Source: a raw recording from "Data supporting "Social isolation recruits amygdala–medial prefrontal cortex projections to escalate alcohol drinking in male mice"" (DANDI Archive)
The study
The authors image neurons of the basolateral amygdala (BLA) or medial prefrontal cortex in male mice before or during social isolation, in a cued two-bottle drinking task or a resident-intruder task, and ask how isolation and the amygdala-prefrontal pathway affect alcohol drinking and neural responses to alcohol and social contact.

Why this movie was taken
It is one trial (24 of 30) from one of many sessions, not chosen for what it shows. Freely moving mouse Cohort9-M5-1, before isolation, 15% alcohol versus water. BLA, one-photon miniscope through a GRIN lens; GCaMP7f brightens when a neuron is active. Left: background-filtered fluorescence. Right: rise above each pixel's 25th percentile in this clip, a difference and not dF/F. Clip 0 to 59.7 s, 200 frames, 3 raw frames averaged in each, about 0.3 s apart. Cue light at 9.8 s signals about a minute of access to both bottles. Alcohol lick: 47.4 s. Water licks: 24.5, 32.8-33.9, 44.3-44.6 and 50.3-56.2 s. Spatial scale not recorded; view may be rotated or mirrored. No motion or bleaching correction was made for this clip; the behaviour is not visible.

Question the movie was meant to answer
Does fluorescence of BLA cells change around the cue or the alcohol and water licks, and if so when and where?

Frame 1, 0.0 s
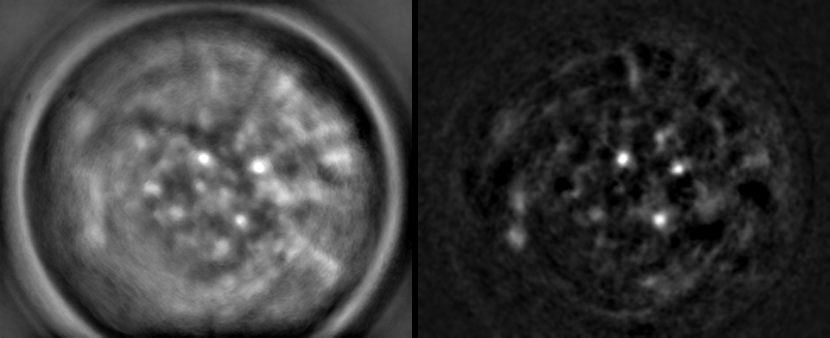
The basolateral amygdala is a cortex-like nucleus, made up mostly of glutamatergic projection neurons held in check by local interneurons. Other work shows that it assigns value to cues and outcomes and passes this on to prefrontal cortex, striatum and central amygdala, with distinct but intermingled cells preferring different events (PMC6281657). When a neuron fires, calcium enters through voltage-gated channels and binds GCaMP7f, so its soma brightens within a fraction of a second. How fast it dims depends on the cell's calcium load and clearance as well as on the indicator, which in fly visual neurons falls by half in about 0.28 s (PMC10060165). It reports bursts better than single spikes. This trial asks whether such cells change their activity at the cue (9.8 s), and then at water or alcohol licks.

Nearly ten seconds before the cue, the network is already active but sparsely so. Three compact, soma-sized spots near the middle of the field stand well above their own low levels in the difference view, so these neurons have probably fired within the last few seconds. Several other spots are bright only in the filtered view, which suggests steady resting fluorescence rather than activity now. Fainter, broader patches, including a pair near the lens edge, could be out-of-focus cells, neuropil or tissue movement. With no cue or lick yet, this is spontaneous or behaviour-related activity that later responses must exceed.

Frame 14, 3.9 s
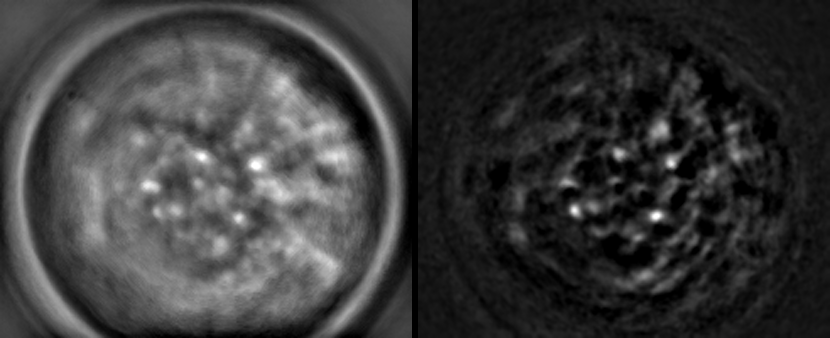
The spontaneous activity is shifting between cells, still well before the cue. Of the three bright neurons, the uppermost and the rightmost lose about half their signal over almost four seconds, even when each soma is followed as the tissue moves, whereas the lowest dims only slightly. These fades are slower than the indicator itself requires, but they need not mean continued firing, because calcium may simply leave these somata slowly. Bleaching is an unlikely cause, as the cells fade by different amounts.

Meanwhile a neuron on the opposite side of the central group becomes active: a compact spot appears at 3.3 s and is stronger by 3.9 s, and the filtered view now shows it beside a neighbour that was already visible. The broader patch above the trio roughly doubles its signal by 1.5 s and stays bright, so it is probably an out-of-focus cell, or several overlapping cells, with a real calcium rise.

By 3.9 s the tissue has shifted slightly, producing paired bright and dark edges across the field, so that widespread texture is not a population response.

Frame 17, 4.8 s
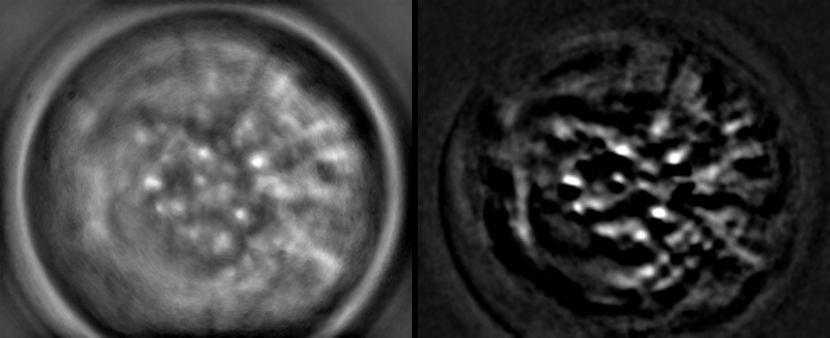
The brain tissue, rather than the neural population, makes the largest change here: between 4.5 and 4.8 s it moves abruptly relative to the lens. In the filtered view all the recognisable somata shift together by a fraction of a cell width while the lens rim stays put, and the difference view fills with bright edges paired with dark ones on the opposite side. A step this uniform within 0.3 s probably reflects a head or body movement pulling on the tissue, although the behaviour cannot be seen.

Before the step, activity is nearly stable. The neuron that became active at 3.3 s peaks near 3.9 s and is dimming by 4.8 s even when its position is followed, as expected of a brief burst whose calcium is clearing.

Stable cells can light up this strongly just by moving, so a flash during the jolt is not evidence of firing. The trio's slow fade is different: it was under way while the tissue was fairly still and remains when the somata are followed, so it reflects falling calcium.

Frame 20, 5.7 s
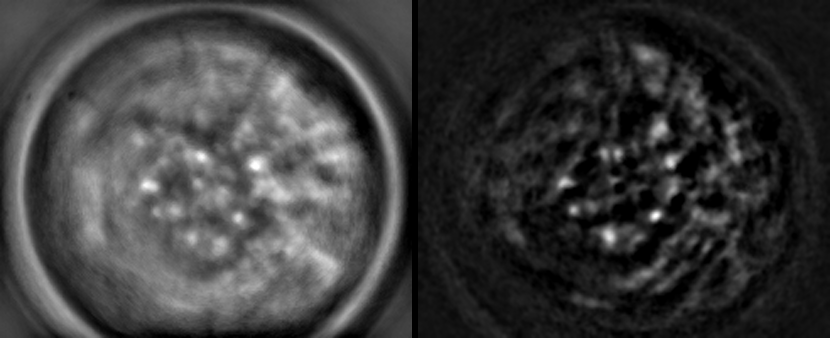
The brain tissue settles back after its jolt, and as the motion clears a few neurons remain that are probably truly active. The tissue holds its displaced position through 5.1 s, then moves most of the way back by 5.4 s. By 5.7 s the paired edges are much weaker and some point a different way, so it has not returned exactly to its usual position. The population-wide brightening collapses with that return, which supports movement rather than synchronous firing.

The best candidate for new activity is a neuron low in the central group. It strengthens from 5.1 s and stays bright and compact at 5.7 s while the motion pattern fades, and it also stands out better in the filtered view. Its neighbour toward the lens centre stays bright throughout, suggesting sustained calcium. The rightmost bright cell still has a dark flank, so its signal remains uncertain. With the cue four seconds away, any such firing is spontaneous or perhaps movement-related.

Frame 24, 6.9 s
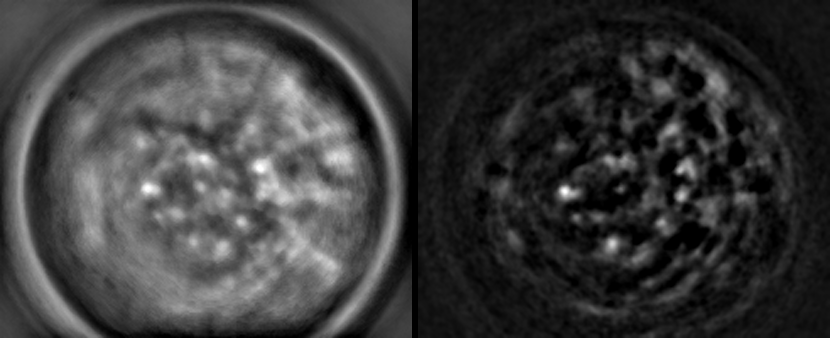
The tissue comes almost to rest at 6.6 s, and this brief pause separates neurons with raised calcium from those that only seemed brighter because they moved. It shows that several neurons are being recruited just after the jolt. The paired edges nearly vanish, leaving a sparse set of spots: the lowest neuron of the central group, its neighbour, a close pair above them, a cell at the group's far side and the broad upper patch. The lowest neuron rose by 5.4 s and holds nearly level to 6.9 s, so its calcium is still high. Its neighbour, the lowest of the opening trio, dims over the second half of the interval as calcium clears.

The far-side cell climbs steadily from 5.4 to 6.9 s through different tissue positions, so this is a real calcium rise. So is a fainter spot just below the rightmost bright cell, which starts at about 5.4 s and is visible at 6.6 s. The rightmost bright cell itself is weak at rest; it was already fading before the jolt, so its flash then was mostly displacement.

By 6.9 s the somata shift together again, and the new dark patches belong to that shift. With the cue still about three seconds away, the cluster of onsets could accompany the animal's movement or be chance.

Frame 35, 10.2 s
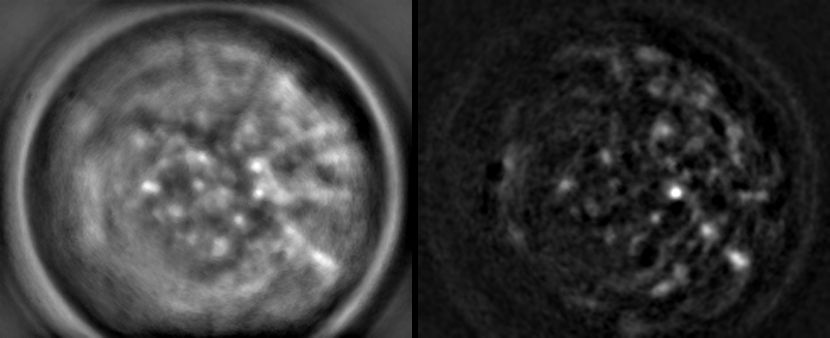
Activity is passing to a different set of neurons, and this begins before the cue. A compact neuron next to a steadily bright cell, on the side of the central group nearer the radial streaks, began to gain calcium as the tissue settled from the jolt. It keeps climbing until about 9.6 s and is bright at 10.2 s in the filtered view too. A rise lasting more than four seconds outlasts the indicator's delay, so repeated firing is likely. A second neuron, nearer the lens edge, starts near 7 s, is clear by 8.1 s and levels off by 9 s. A third signal emerges still farther out from 9.3 s and is stronger at 10.2 s. It is elongated along a bright streak, so it may be a process or a soma distorted near the edge of the lens.

The lowest central neuron fades over the same period as its calcium clears.

All three signals precede the 9.8 s cue, so the cue did not start them. The third is only half-risen at the cue and its growth survives correction for the tissue shift at 10.2 s, so a cue contribution to its later climb cannot be excluded. At 0.4 s after the cue, no broad response is evident.

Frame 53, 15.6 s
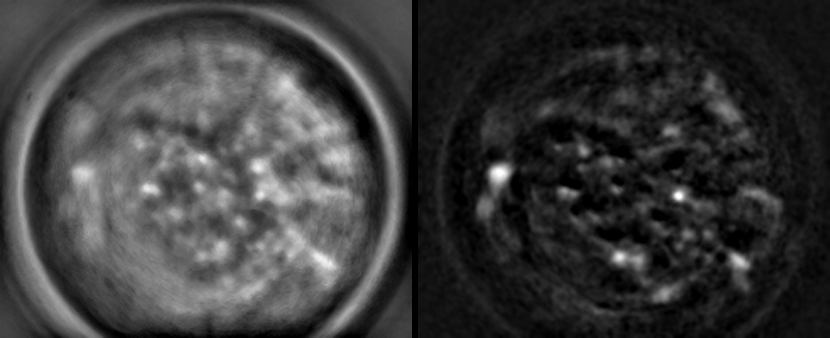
A cell near the lens edge, on the far side of the central group, becomes strongly active after the cue. Its signal is faint at 12.0 s, clear at 12.9 s and brightest around 13.8 to 14.7 s, and a compact spot also emerges there in the filtered view. Nearby texture stays quiet during most of this rise, so calcium entry from repeated firing is more likely than displacement. The same area was unusually dark through 11.1 s, so it rises from a low level, though movement or defocus at the edge could contribute. An onset about two seconds after the cue suggests a delayed cue response, approach-related activity or coincidence; one trial cannot tell.

The outer signal along the streak kept growing until about 12.0 s while the tissue was fairly still, which supports real activity, then declined. The neuron inward of it also faded, while the compact central-group neuron dims slowly from its peak.

More neurons join between about 13.8 and 15.6 s, four to six seconds after the cue. The clearest is a soma low in the central group, which begins near 14.7 s and is bright by 15.6 s; its rise survives the small shift at that moment. Three weaker signals rise on the streak side. No licks have occurred yet, so approach, expectation or spontaneous firing could drive them.

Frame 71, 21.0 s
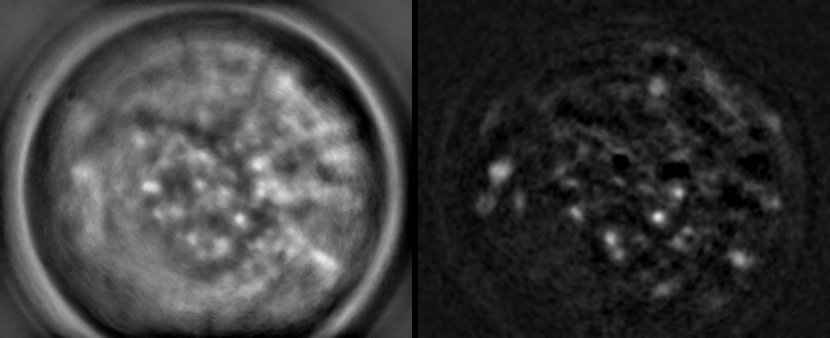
The active set of neurons is changing again, cell by cell, while the bottles are available and before the first lick. A neuron on the side of the central group nearer the radial streaks is faint at 19.2 s, clear by 20.1 s and still bright at 21.0 s, in the filtered view too. It is the lowest member of the opening trio, active again. A broader signal toward the upper lens edge brightens from about 16 s, peaks near 18 s and lasts, perhaps from a slightly out-of-focus soma.

The soma low in the central group stays raised and a second low soma joins it at about 18.0 s, peaking near 19.2 s before dimming. This second cell is the lowest neuron that was active around 5 to 7 s, so it fires repeatedly without any lick. The cue-delayed edge cell and the compact central neuron decline over many seconds, as slow calcium clearance alone could explain.

By 21.0 s two steadily bright somata, the upper central one and the right one of the opening trio, have fallen below their low reference levels. They have been dimming gradually since the start, so this is a long decline in calcium rather than a sudden drop or displacement. The staggered timing argues against one synchronous response to the cue.

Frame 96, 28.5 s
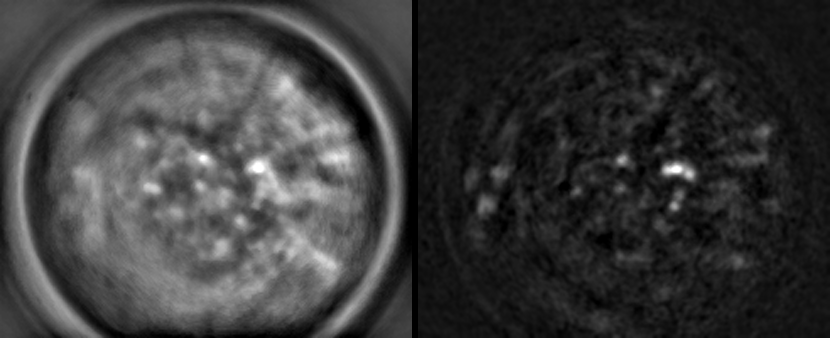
Two neurons that had been dimming since the start become strongly active around the first water lick at 24.5 s. These are the steadily bright somata I saw fall below their low reference levels, and both keep falling through 24.0 s. The cell nearer the radial streaks starts to recover in the 24.3 s frame, while the tissue is still at rest. That frame spans only 0.3 s, so its firing began just before or at the lick. The upper central soma follows from about 24.9 s. By 26.1 s both are above reference and brighter in the filtered view, and they are still raised at 28.5 s when motion texture has faded. The streak-side cell ends brighter, with a small adjoining spot, but measured from their low points the two rises are nearly as large.

The early onset fits approach or the start of licking better than water taste for the first cell; the second could follow contact or taste. One lick cannot separate these.

Two other neurons fire before the lick: the far-side neuron active at 3.3 s returns at about 21 s, and a small cell below the streak-side soma brightens from 21.0 s. The low pair and the trio neuron active at 21.0 s fade, while near the far lens edge one spot dims as a neighbour brightens by 27.3 s.

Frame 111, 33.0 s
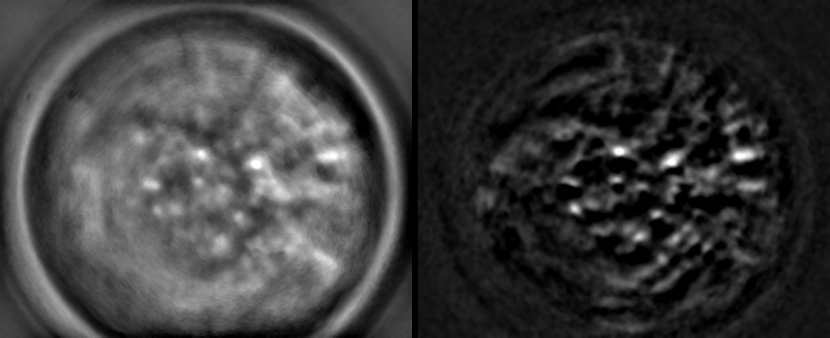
The post-lick neuron's activity is winding down, while two other cells become active before the second round of water licks. The neuron near the radial streaks and its small adjoining spot dim gradually from 28.5 s and are weak by 32.4 s, falling by half in roughly six to ten seconds. Other cells in this field also take several seconds to fade, so slow calcium clearance can account for this without continued firing. The spots near the far lens edge also decline.

On the streak side, a small signal at the lens edge strengthens from about 27.6 to 30.0 s. A larger one just inward of it is clear by 31.5 s and remains at 32.4 s, when the tissue is fairly still, so real calcium entry is likely. A compact neuron on the opposite side of the central group also appears by 32.4 s, beside a cell still below its low reference. This is the neuron that fired at 3.3 and 21 s, so it fires repeatedly without licks. These onsets precede the 32.8 s licks, so water contact then did not trigger them; approach or chance could.

By 33.0 s, during licking, the tissue jolts strongly, probably from movement of the animal, hiding any immediate lick response.

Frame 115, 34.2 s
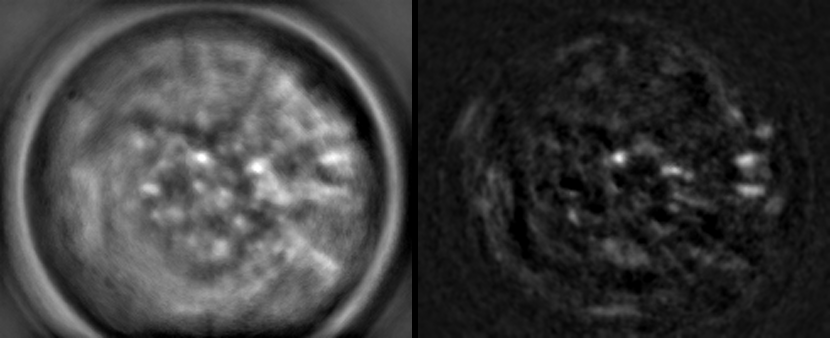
The upper central soma again has clearly raised calcium around the second water bout (32.8-33.9 s). It stays compact and strong as the tissue settles, most convincingly at 33.9 s when the motion texture is nearly gone. Its signal began to recover at about 32 s, just before the licks, and climbs further from 33.6 s, so approach may contribute as well as licking or taste. The post-lick neuron nearer the radial streaks is also above reference, with its small adjoining spot, but both are only continuing their decline from the first lick. This neuron shows no new rise at this bout, so it does not respond to every water contact.

Two elongated signals on the streak side survive the return to rest. The upper one was active before these licks. The lower one starts at about 32.4 s and rises mainly during the bout, making it another candidate for activity linked to approach or licking. The compact neuron across the central group fades by 34.2 s as its calcium clears.

The widespread brightness at 33.0-33.3 s collapses by 33.9 s, so it was mostly displacement. A faint, broad low patch at 34.2 s accompanies a new small shift and remains uncertain.

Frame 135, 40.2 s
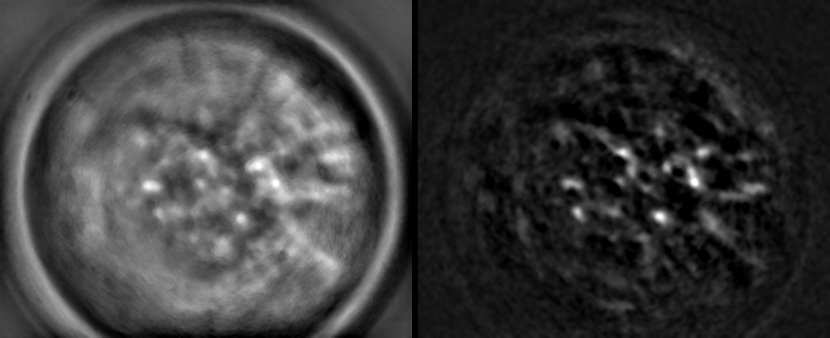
The active set of neurons turns over between water bouts, with the densest burst of recruitment so far and no lick or cue to explain it. First, the soma low in the central group brightens within the faint patch I called uncertain: it starts at 34.2 s, within about half a second of the last lick, is clear by 35.1 s and falls by half in about three seconds. It could be a late outcome response, but the same neuron also fired near 5 and 18 s without licks. The upper central neuron dims gradually after the bout.

Then about ten neurons start to brighten between roughly 36.5 and 39 s. Two compact ones beside the earlier post-lick cell are clear by 38.1 s and stay bright at 39.3 s when most motion texture is gone. Others include a central soma near 37 s, the repeatedly active neuron across the group, the far-side soma and a spot on the inner flank of the post-lick cell. Their rises remain when the somata are followed and outlast the shifts, so real calcium entry is likely. The upper of the two outer signals weakens.

Another low central neuron, the lowest of the opening trio, starts at about 38.4 s and is strong at 40.2 s. The clustering suggests a shared input or behavioural state, such as the movement that shifts the tissue.

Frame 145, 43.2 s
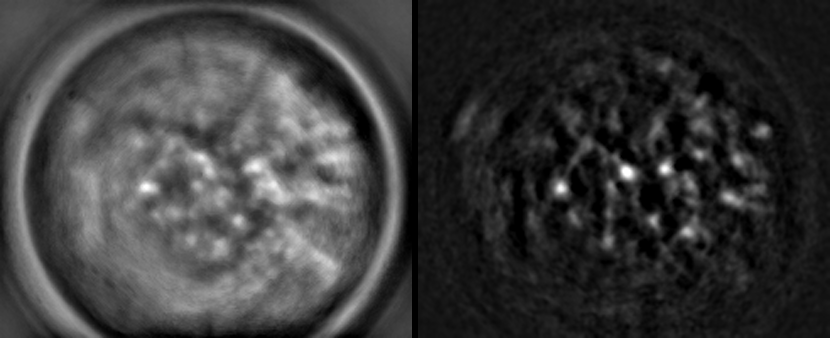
Before the third water bout at 44.3 s, a small set of neurons is gaining calcium. A cell just below the steadily bright upper central soma, which began to brighten at about 38 s, becomes prominent as the tissue settles at 41.1 s and reaches its peak near 43.5 s. A climb of more than five seconds is far longer than the indicator's rise, so this neuron is probably firing repeatedly. A second neuron, low on the streak side, starts near 40.8 s, is clear by 41.7 s, stays bright through 42.6 s and then weakens slightly. A third signal near the lens edge also persists across tissue positions. These onsets come seconds before the licks, so approach-related or spontaneous activity is likelier than water taste.

The low central neuron seen at 40.2 s remains visible when the tissue is still, then fades, which supports real but motion-inflated activity. The streak-side pair weakens too. Beside the post-lick cell, the spot on its inner flank stays raised throughout, while the post-lick soma itself remains near its low reference. The flashes at 41.7 and 43.2 s come from this neighbouring signal, brightened by tissue position, rather than renewed firing of the post-lick cell.

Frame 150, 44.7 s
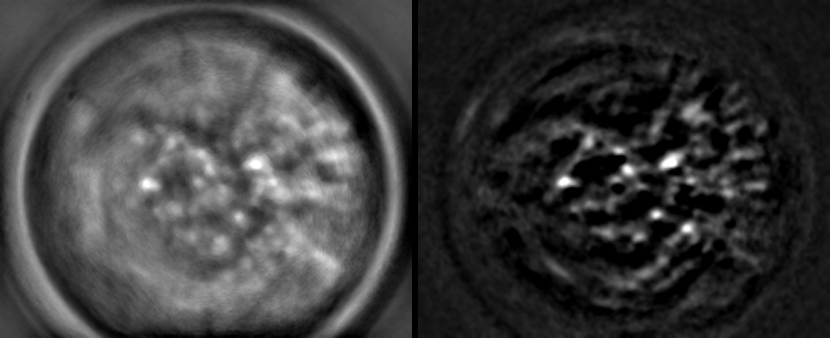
Activity builds in a few neurons just before the third water bout, so water contact cannot have started it. The strong post-lick cell is near its low reference at 43.2 s, starts to brighten at 43.5 s and strengthens through 44.1 s while the tissue is almost still. This is renewed calcium entry that begins about 0.8 s before licking, perhaps linked to approach. The signal on its inner flank was already raised, while its small adjoining spot hardly changes. A compact soma on the far upper side of the central group also rises from about 43 s and is bright by 44.1 s.

The neuron just below the steadily bright upper central soma stays strong in quiet tissue, confirming that its activity at 43.2 s was not mainly motion; it dims slightly by 44.4 s.

At 44.4 s, just after licking starts at 44.3 s, no broad response appears. By 44.7 s the tissue jolts, probably with the animal's movement. The post-lick cell is brighter in both views, but the jolt leaves a lick-related increase unproven.

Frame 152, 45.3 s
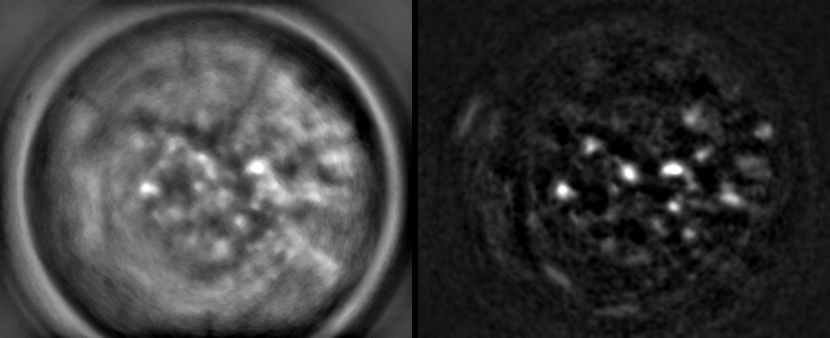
A selective group of neurons carries raised calcium just after the third water bout (44.3-44.6 s), and it is now visible because the tissue comes nearly to rest. The strong post-lick cell near the radial streaks stays bright and compact through 45.3 s as the motion texture fades, so its increase at 44.7 s was not only displacement. It has risen around two of the three water bouts, the first and third, and at the second it was only fading. Its latest rise began before licking, so approach or expectation may contribute as well as water contact.

The neuron just below the steadily bright upper central soma stays near its plateau, and a bright soma on the far side of the group strengthens, probably from renewed firing. A small cell below the post-lick neuron starts between 44.4 and 44.7 s and is clear at 45.3 s. It is the better candidate for a response that follows licking, although it also brightened near 21 s with no lick.

Two low spots that flared during the jolt weaken as the tissue settles, so displacement exaggerated them. The alcohol lick is still two seconds away.

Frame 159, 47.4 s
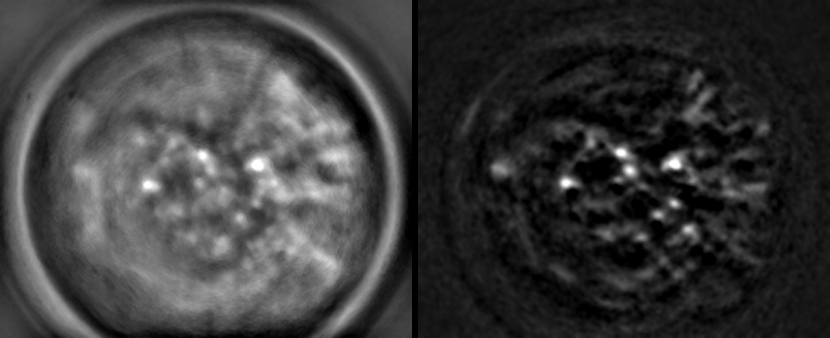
The upper central soma is recruited before the alcohol lick at 47.4 s, so alcohol taste cannot have started its activity. It is close to its low reference at 45.3 s, emerges beside its already active lower neighbour at 45.9 s, and strengthens through 46.2 and 46.8 s while the tissue is nearly still. Repeated firing is therefore likely. This cell was also raised around the first two water bouts, so its rise within about a second after the third could be a delayed water response, although movement toward the alcohol bottle or anticipation would fit too.

The small cell below the post-lick neuron peaks near 45.6 to 45.9 s and then fades only slowly. The post-lick neuron itself remains bright. A broader signal at the far-side lens edge starts at about 46.5 s and grows, probably from a slightly defocused cell. It is the same edge cell that rose about two seconds after the cue, and its return without a cue weakens the idea that it reports the cue specifically. Another broad signal, toward the upper edge on the streak side, also begins to rise before the alcohol lick.

At 47.4 s no broad alcohol response is evident, but the tissue shifts again and calcium has had little time to rise.

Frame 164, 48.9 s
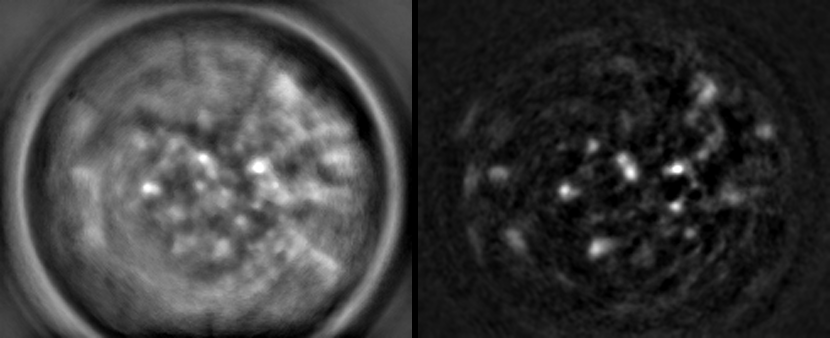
Two neurons gain calcium about a second after the alcohol lick, making them the first candidates for an alcohol response. A signal low on the far-side lens edge appears at 48.0 to 48.3 s, and a soma low in the central group emerges at 48.6 s and strengthens by 48.9 s, when it also stands out better in the filtered view. Both are clear at 48.6 s, when the tissue is nearly still, so firing is likelier than displacement. The edge signal is broad, so it may be defocused; it was also bright at the start of the trial, so it is not specific to alcohol. With one lick, alcohol taste cannot be separated from licking, movement or chance.

Most other active cells were recruited before the lick, including the broad upper-edge signal on the streak side, which is still climbing. The post-lick neuron stays bright, while the upper central soma dims relative to its lower neighbour as its calcium clears. The broad far-side edge signal also weakens, and the small cell below the post-lick neuron remains clear at rest. No population-wide response appears.

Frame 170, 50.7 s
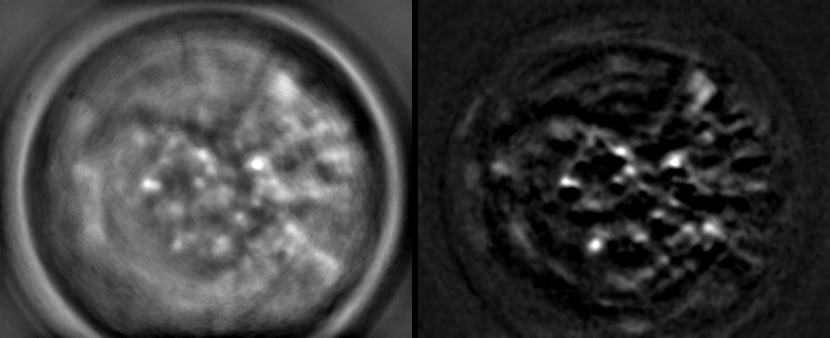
The low central neuron completes its calcium rise after the alcohol lick, making it the stronger of the two candidate alcohol responses. Its soma brightens from 48.6 s to a peak at 49.5 s, before the larger tissue shift, and stays compact and bright through 50.7 s as the surrounding motion pattern changes. It dims only slightly after the peak, which slow calcium clearance can explain without further firing. Because the rise precedes the water licks beginning at 50.3 s, water contact did not start it, but taste after-effects, leaving the alcohol bottle or moving toward water all fit.

The other candidate, low on the far-side lens edge, blurs into motion streaks, but following the tissue shows it slowly fading from its plateau.

The post-lick neuron was already active before this water bout and does not rise with it. A low streak-side soma starts to brighten at 49.5 s, while the tissue is fairly still and about 0.8 s before the licks, so approach may recruit it. From 50.4 s the tissue shifts strongly, so the upper central soma's apparent recovery, the bright far-side soma with its dark flank and the other low streak-side spots are not secure water responses.

